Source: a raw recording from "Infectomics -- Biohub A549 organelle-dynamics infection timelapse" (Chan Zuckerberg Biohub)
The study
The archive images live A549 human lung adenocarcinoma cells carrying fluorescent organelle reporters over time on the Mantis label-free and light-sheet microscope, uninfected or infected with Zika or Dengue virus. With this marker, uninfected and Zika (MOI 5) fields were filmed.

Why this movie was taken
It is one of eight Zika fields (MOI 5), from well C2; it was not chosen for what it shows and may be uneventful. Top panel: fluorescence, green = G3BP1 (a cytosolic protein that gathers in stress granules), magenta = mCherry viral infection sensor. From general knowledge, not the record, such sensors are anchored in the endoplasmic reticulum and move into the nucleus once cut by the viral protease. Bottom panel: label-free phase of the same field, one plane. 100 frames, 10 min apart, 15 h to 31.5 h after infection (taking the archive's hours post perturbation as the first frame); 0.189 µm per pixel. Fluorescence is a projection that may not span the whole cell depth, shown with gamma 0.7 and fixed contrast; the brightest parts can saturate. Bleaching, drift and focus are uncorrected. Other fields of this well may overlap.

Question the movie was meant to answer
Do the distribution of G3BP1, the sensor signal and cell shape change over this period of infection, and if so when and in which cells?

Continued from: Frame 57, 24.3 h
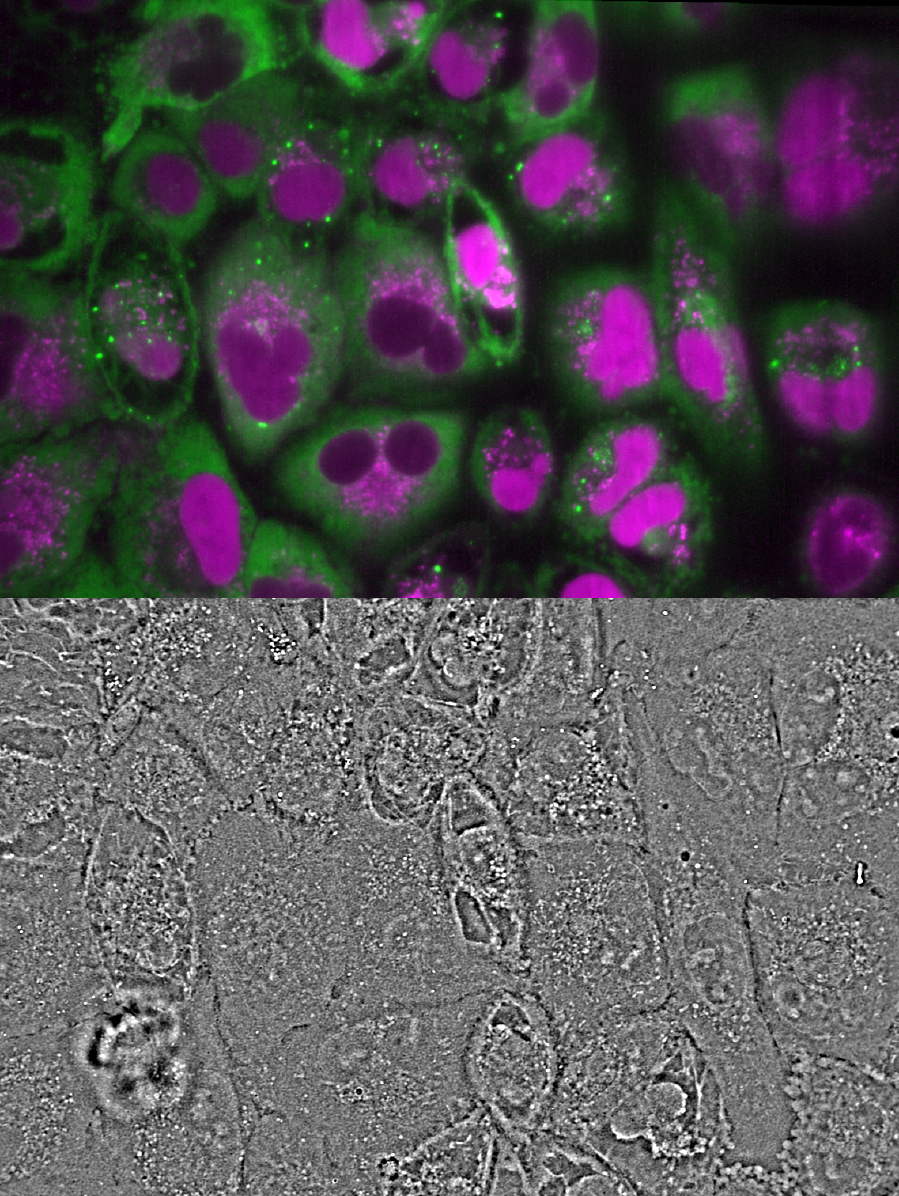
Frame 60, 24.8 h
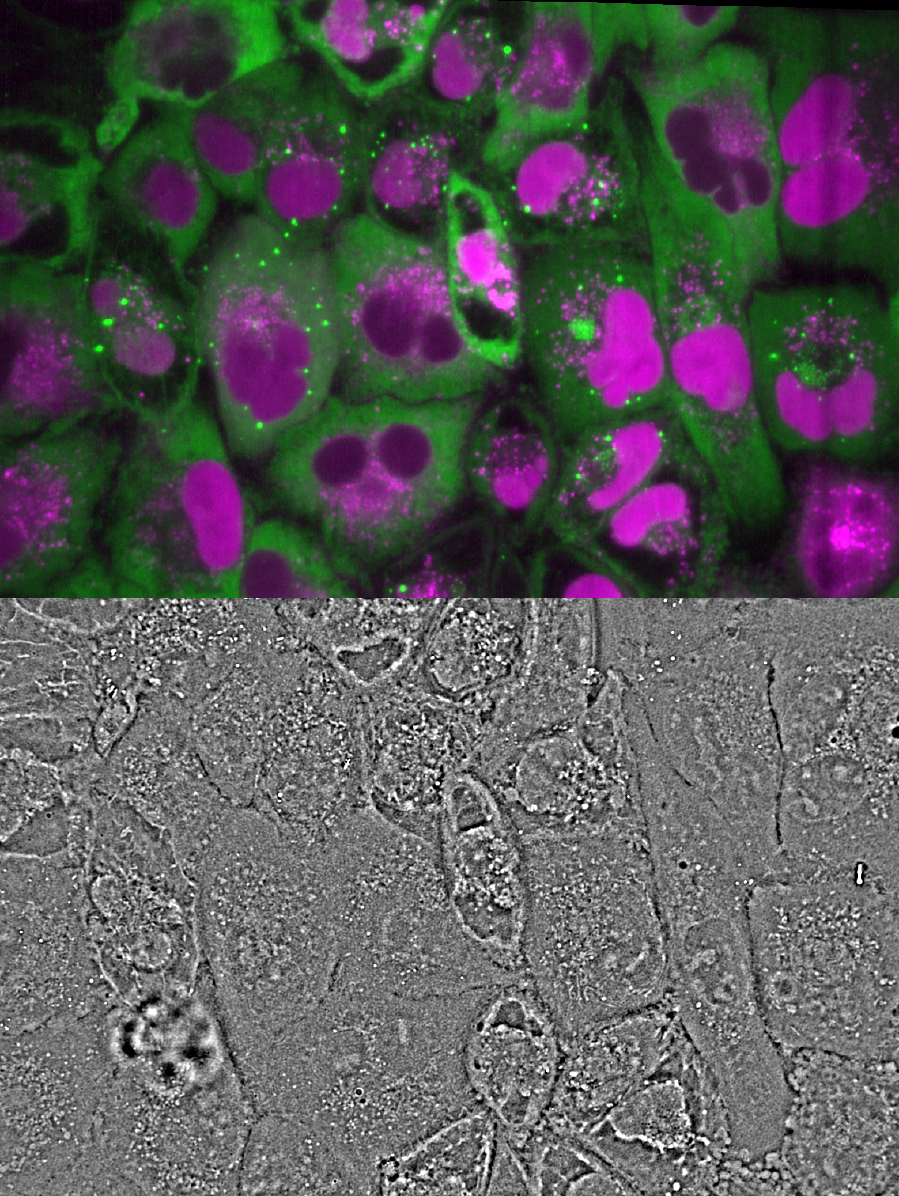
The return of G3BP1 in the right-hand cells by 24.5 h confirms that its loss was defocus, so I read their recovered foci as persistence. In the cell right of the spindle, a compact juxtanuclear G3BP1 assembly coexists with separate peripheral foci. The right-edge cell keeps a G3BP1 cluster in the hollow beside its nucleus. These larger assemblies may be merged granules or G3BP1 recruited near viral RNA, but no viral marker tests that.

The lobed cell left of centre sustains its response: its nuclear sensor is now about twice its early level, and its G3BP1 foci are fewer and larger than when they first appeared, set in still-diffuse G3BP1. The darkest neighbours remain free of foci, so protease activity rather than nuclear lobing seems to separate the two groups. In the first responder, foci become fewer and larger as its core and outline deform, consistent with fusion.

Vacuolation advances in the upper-central cell, where large lumens thin the cytoplasm into a G3BP1 shell. The spindle's cavities persist without rupture.

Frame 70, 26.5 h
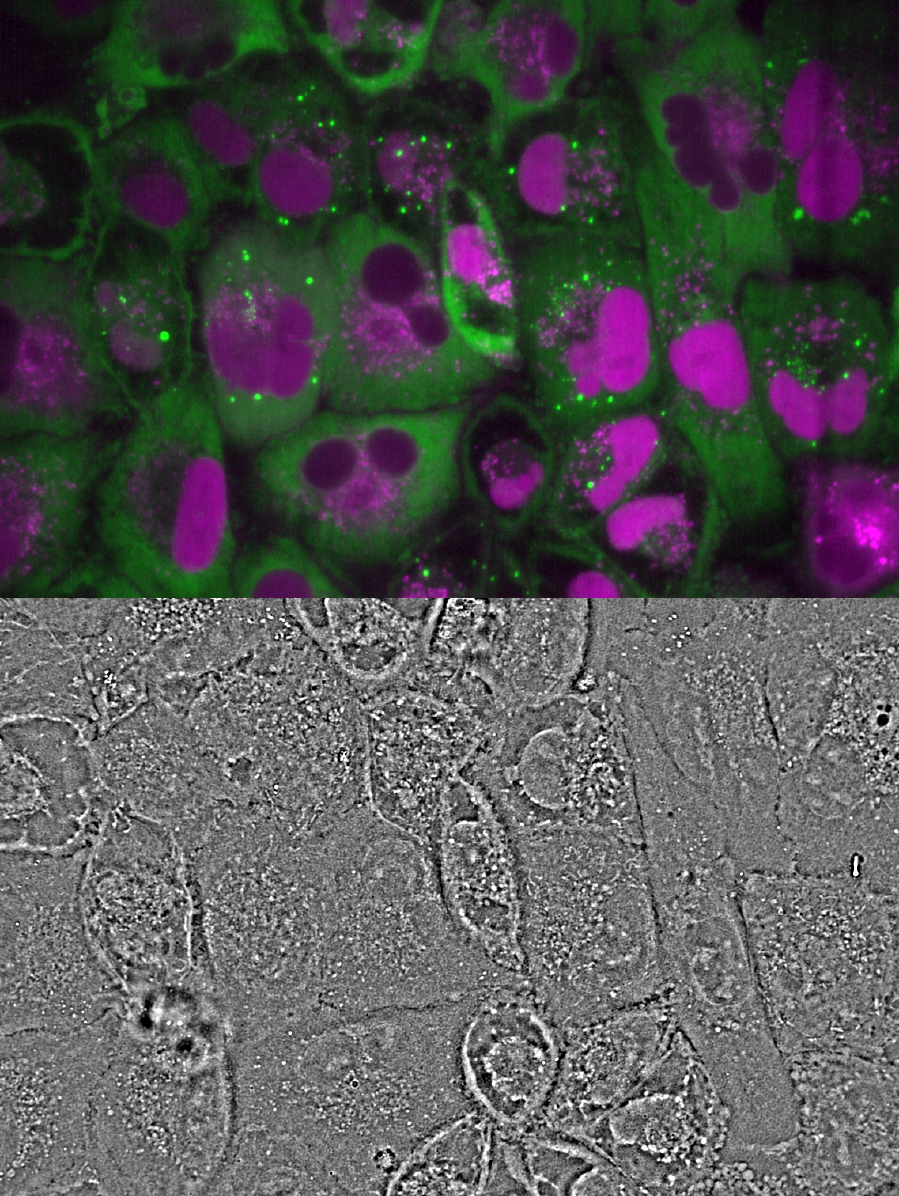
The A549 cell right of the spindle breaks up its compact juxtanuclear G3BP1 assembly while keeping the stress response. The patch is dense at 25.3 h, grainy by 25.7–25.8 h, a cluster of small separate foci in the same place by 26.0–26.2 h, and dispersed around the nucleus by 26.5 h. The right-edge cell's juxtanuclear cluster loosens too. The patch therefore appears to be a dense cluster of granules, or a reservoir that resolves into them, rather than a pool unrelated to the foci; the imaging cannot tell whether G3BP1 also exchanges through the cytosol.

Condensation also reaches the sensor-filled cell at the upper right, where foci gather below its paired nuclei by 26.5 h. The lobed cell left of centre keeps its foci, while the darkest nuclei still lie in cells with diffuse G3BP1.

Vacuoles now nearly encircle the cores of the left-edge cell and the small cell below the spindle. The latter rounds and its nuclear sensor dims, probably marking worsening injury, but it has not visibly lysed. The spindle's lower cavity shrinks, so its swelling is partly reversible.

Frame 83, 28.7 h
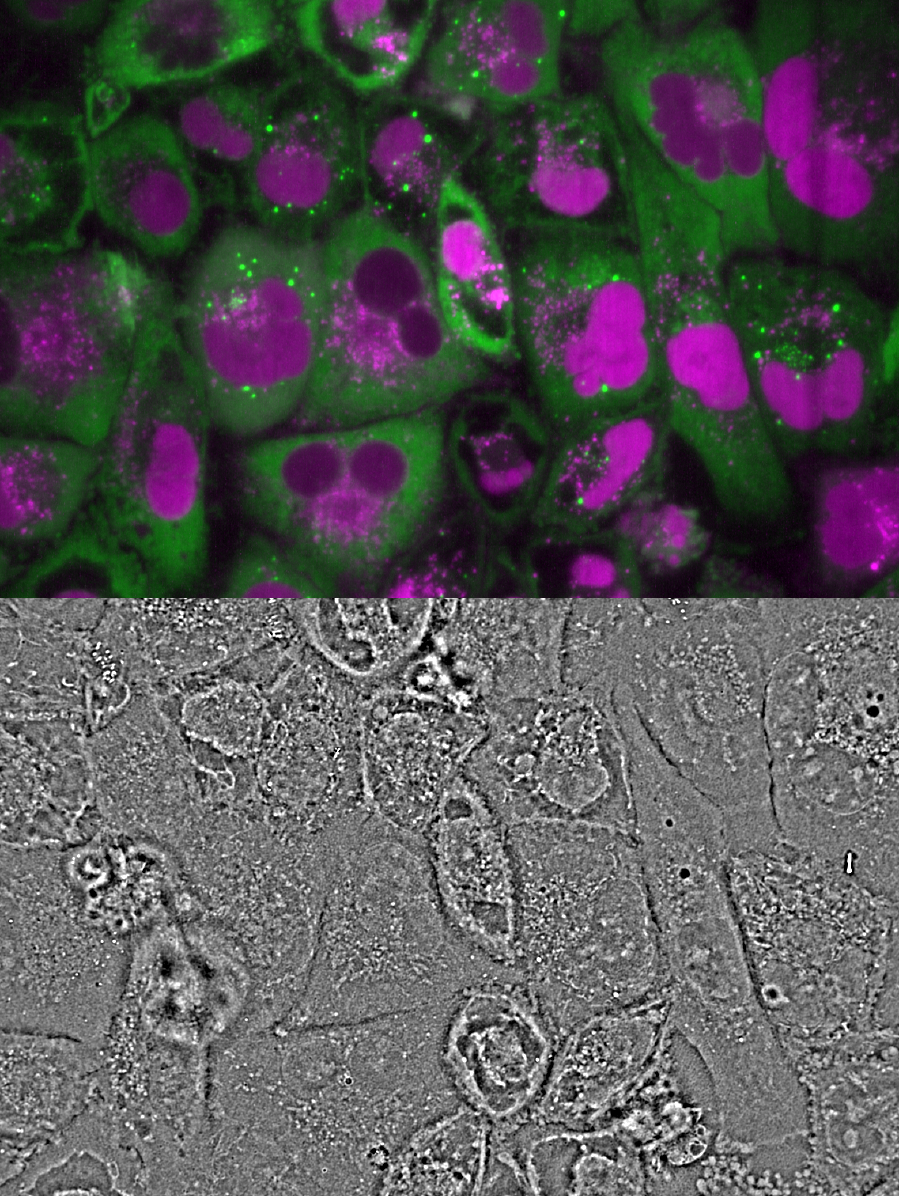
Three infected-field cells now die within about two hours, each collapsing quickly into a blebbed body. The first G3BP1 responder, foci-bearing and vacuolated at 26.5 h, has contracted by 26.8 h, and its neighbours later spread over the vacated area. A cell at the upper-central edge blebs at about the same time. The lower of the paired sensor-filled cells right of the small vacuolated cell holds its shape until 27.7 h, contracts around its nucleus by 28.0 h and blebs by 28.3 h; its nucleus then dims and breaks into rounded, sensor-filled pieces by 28.7 h. Some sensor is therefore lost and the rest is retained, which looks apoptotic, but no caspase marker tests it.

Vacuolation still does not commit a cell to death at once: the left-edge cell gains G3BP1 foci in its core from about 28.2 h while phase texture begins to invade its lumen, although a G3BP1-poor crescent remains at 28.7 h. The small cell below the spindle remains swollen but unlysed.

Condensation also reverses. The upper-right cell's foci are largely gone by 27.2 h, though defocus may contribute. In the cell right of the spindle, the cluster of small foci above its nucleus blurs into a hazy G3BP1 patch by 28.0–28.7 h, as if granules and patch can interconvert, although slight defocus could soften it.

Nuclear sensor rises in the multilobed upper-right cell from about 27.5 h, suggesting later protease activation, while its G3BP1 stays diffuse. The darkest-nucleus cells also keep G3BP1 diffuse.

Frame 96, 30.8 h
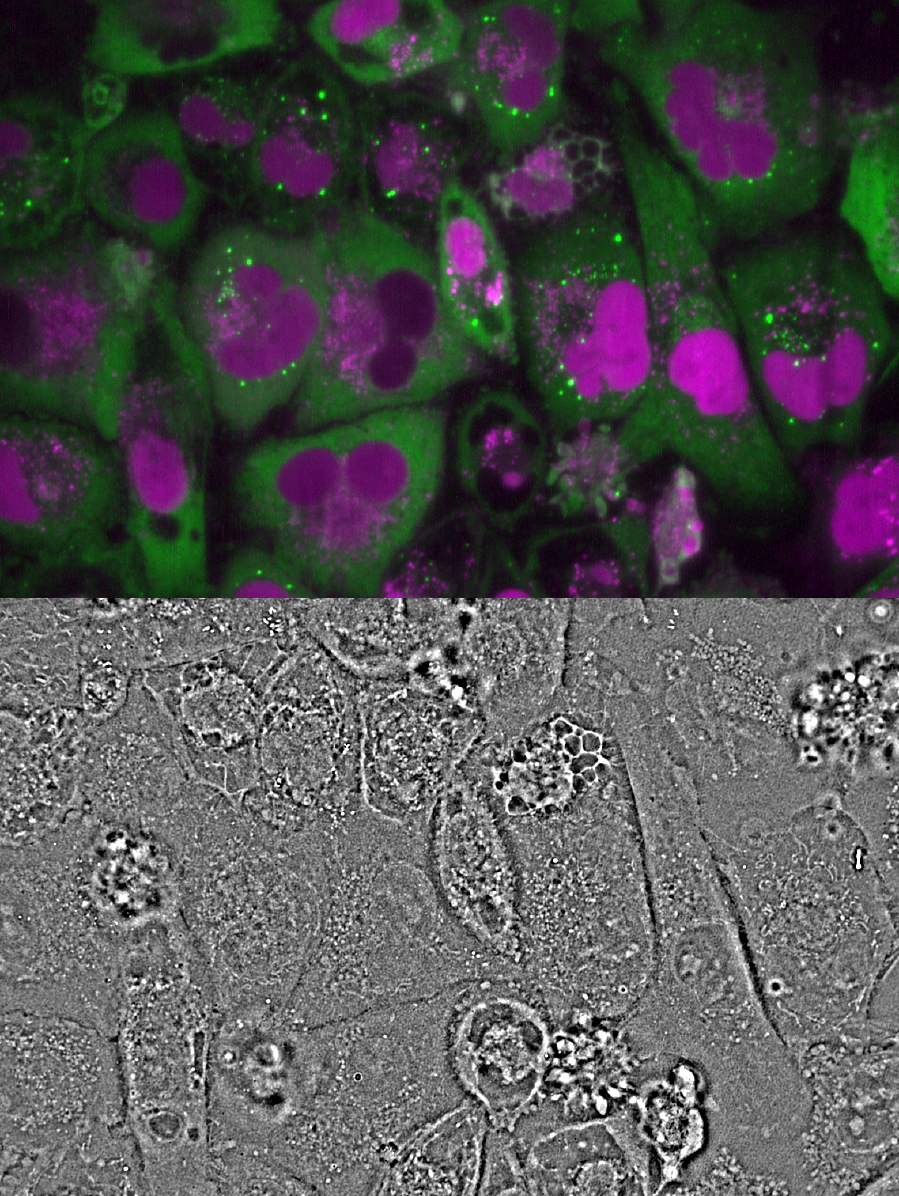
Three more sensor-filled A549 cells die. The surviving cell of the lower pair contracts by 29.0 h, about an hour after its partner. Its G3BP1 turns hazier as most foci vanish, bubble-like vesicles fill its periphery, its nuclear sensor fades, and it blebs by 29.7 h. The cell above and right of the spindle follows by 29.3–29.7 h, becoming a foam whose thin walls hold G3BP1, either packed vacuoles or pressed blebs. The upper-right paired-nucleus cell stays spread until 29.5 h but is a blebbed remnant one frame later, at 29.7 h. It had already lost its obvious foci, so persistent condensation is not required for death. Neighbours spread toward its space.

In the cell right of the spindle, the hazy patch is replaced by a swarm of small round foci by 28.8–29.0 h, so its G3BP1 again resolves into granules. Condensation reaches two further cells: the spindle, with foci by 29.7–30.2 h as its cavity shrinks and its G3BP1 dims, and the multilobed upper-right cell at 30.7 h. The latter's nuclear sensor roughly doubled between about 27 and 30 h, so condensation again follows sensor entry, with a lag of some hours.

The upper-central cell's lumens largely refill, and the left-edge cell's crescent fills with G3BP1-containing cytoplasm by about 30.5–30.8 h, again showing reversible swelling. The small swollen cell persists, but its nuclear sensor shrinks to a remnant. The cell with the darkest nucleus keeps G3BP1 diffuse.

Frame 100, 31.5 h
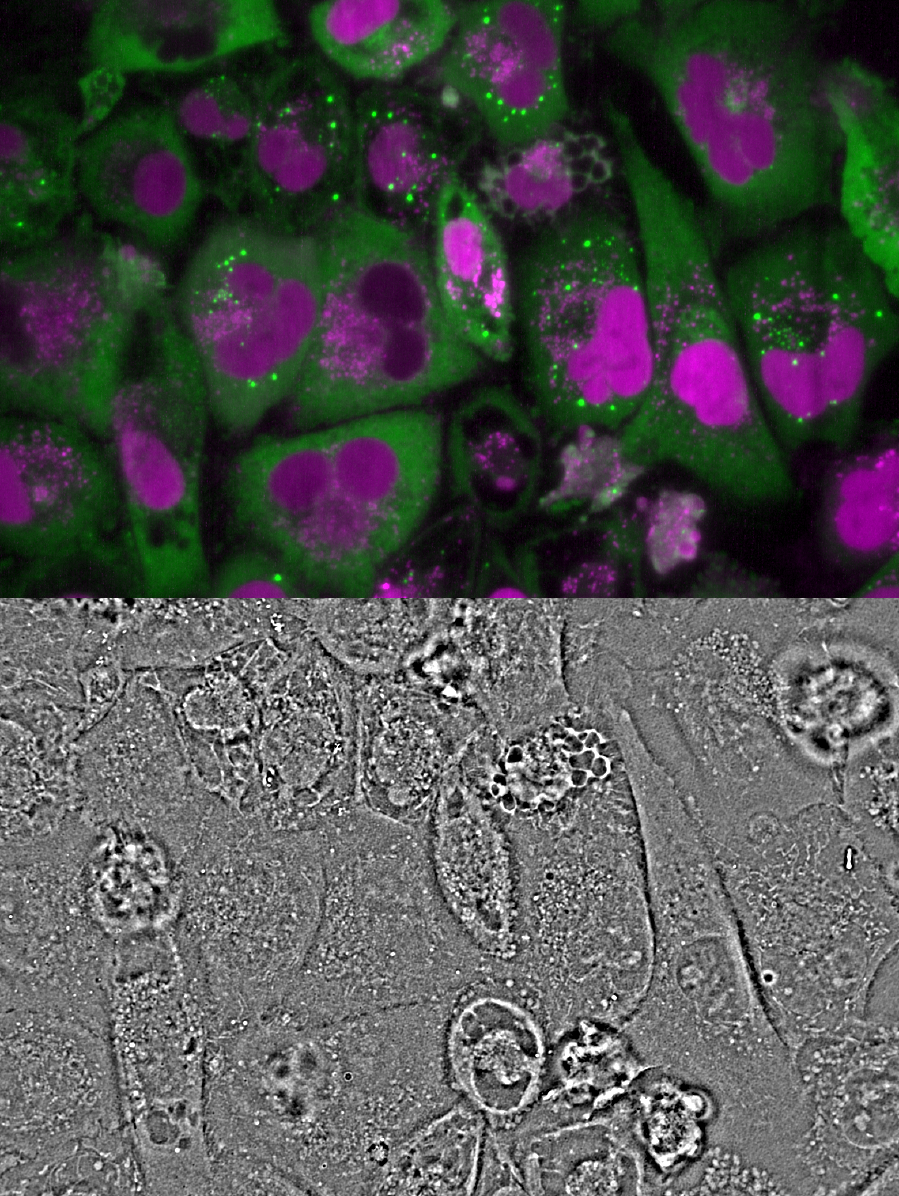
The stress response stays dynamic to the end. In the multilobed upper-right A549 cell, G3BP1 foci fade frame by frame until few remain at 31.5 h, less than an hour after they formed. Nearby cells keep sharp foci, so condensates there are probably dissolving as translation resumes, although local defocus is possible. The cell right of the spindle redistributes its foci around a sensor-rich juxtanuclear zone. The long cell beside it keeps G3BP1 without clear foci despite a strongly sensor-filled nucleus. The paired-nucleus cell below the lobed ones, whose nuclei were dark until about 28 h, has now gained sensor and still keeps G3BP1 diffuse, as does the cell whose nucleus remains darkest.

No new death is evident. The two bodies below lose their separate blebs and become more compact between 31.0 and 31.5 h, while the upper-right remnant becomes rounder, probably by late swelling or detachment. The swollen small cell still has not lysed.

Over the movie, foci, vacuoles and death appear asynchronously, mainly in sensor-positive cells; the first two can reverse. Two uninfected fields of this experiment keep sensor out of nuclei and show almost no G3BP1 foci over the same hours; the rounding cells followed there were dividing. The responses therefore go with infection, although this field cannot show which viral step triggers them.

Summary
Zika RNA is translated and copied on ER membranes. The viral protease can release a sensor like this one into the nucleus [PMC5850402], while stalled translation can condense G3BP1 with mRNA into stress granules. In this A549 sheet, many nuclei already hold sensor at 15 h, unlike nuclei in uninfected fields, but G3BP1 stays dissolved. Cells still divide (17.0–18.2 h, probably again at 17.8–18.5 h, and 22.5–24.3 h), and daughters of sensor-positive cells regain nuclear sensor rapidly. The first clear G3BP1 foci form within one frame, at 19.0 h. Further cells respond individually until about 30.7 h, and some foci later dissolve.

Fluid-filled vacuoles swell from about 19 h, excluding both markers; in several cells they collapse, and cytoplasm refills the space. Seven cells contract and bleb or turn to foam: one at 21.3–22.0 h, then six between 26.5 and 29.7 h. These deaths mostly look apoptotic. Foci and vacuoles often precede death, but neither commits a cell to it. Sensor also enters some initially dark nuclei, so the sheet becomes more sensor-positive while remaining asynchronous.

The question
All three change. G3BP1 moves from diffuse (15.0 h) to foci in the left-side responder (19.0 h), then in many sensor-positive cells (24.3–31.5 h); spot counts in the field rise about tenfold, from roughly 10 per frame at 15–18 h to about 120 by 22 h and 150 by 31 h. Two uninfected fields stay at 4–17 throughout, and a Zika field in another well rises from about 20 to 130, with blebbed bodies too. Nuclear sensor rises in the lobed cell left of centre by 24.3 h, in the multilobed upper-right cell between about 27 and 30 h, and in the paired-nucleus cell after about 28 h. All measured uninfected nuclei stay below their surrounding cytoplasm. Shape changes through vacuolation (24.3, 26.5 h) and blebbing death (remnants at 31.5 h). Nuclear lobing is not an answer, since uninfected cells share it. The changes therefore go with infection, but no independent viral marker shows which viral step causes them. Focus loss near 24.3 h limits comparison of intensity and foci on the right.

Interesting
1. Nuclear sensor precedes condensation where both can be timed. The lobed cell left of centre begins to fill by about 22 h and forms foci at 23.5 h; the multilobed upper-right cell begins to fill near 27.5 h and forms foci at 30.7 h. The paired-nucleus cell fills without foci by the end. Protease activity may mark an earlier stage, with stress sensing thresholded. Moderate confidence from two cells; test with single-cell tracking, a protease inhibitor and PKR knockout.

2. G3BP1 switches between juxtanuclear patches and granules. In the cell right of the spindle, a dense patch breaks into small foci in place at 25.7–26.3 h, they blur into a hazy patch by 28.0–28.7 h, and round foci replace it by 28.8–29.0 h. The patch may be clustered granules, perhaps held at replication membranes. Moderate confidence in the exchange, since small focus shifts may contribute, and low confidence in the site; test with dsRNA, NS3 and poly(A) RNA co-staining, and FRAP.

3. Giant vacuoles reverse: the right-edge cell's lumens collapse between 21.3 and 21.7 h, just as its G3BP1 foci appear, and the left-edge cell refills more slowly, by about 30.8 h. Fluid expulsion or membrane retrieval could explain recovery. I am confident in the reversal, not the mechanism; test with ER and endosomal markers, a fluid-phase dye, and PIKfyve or V-ATPase inhibitors.

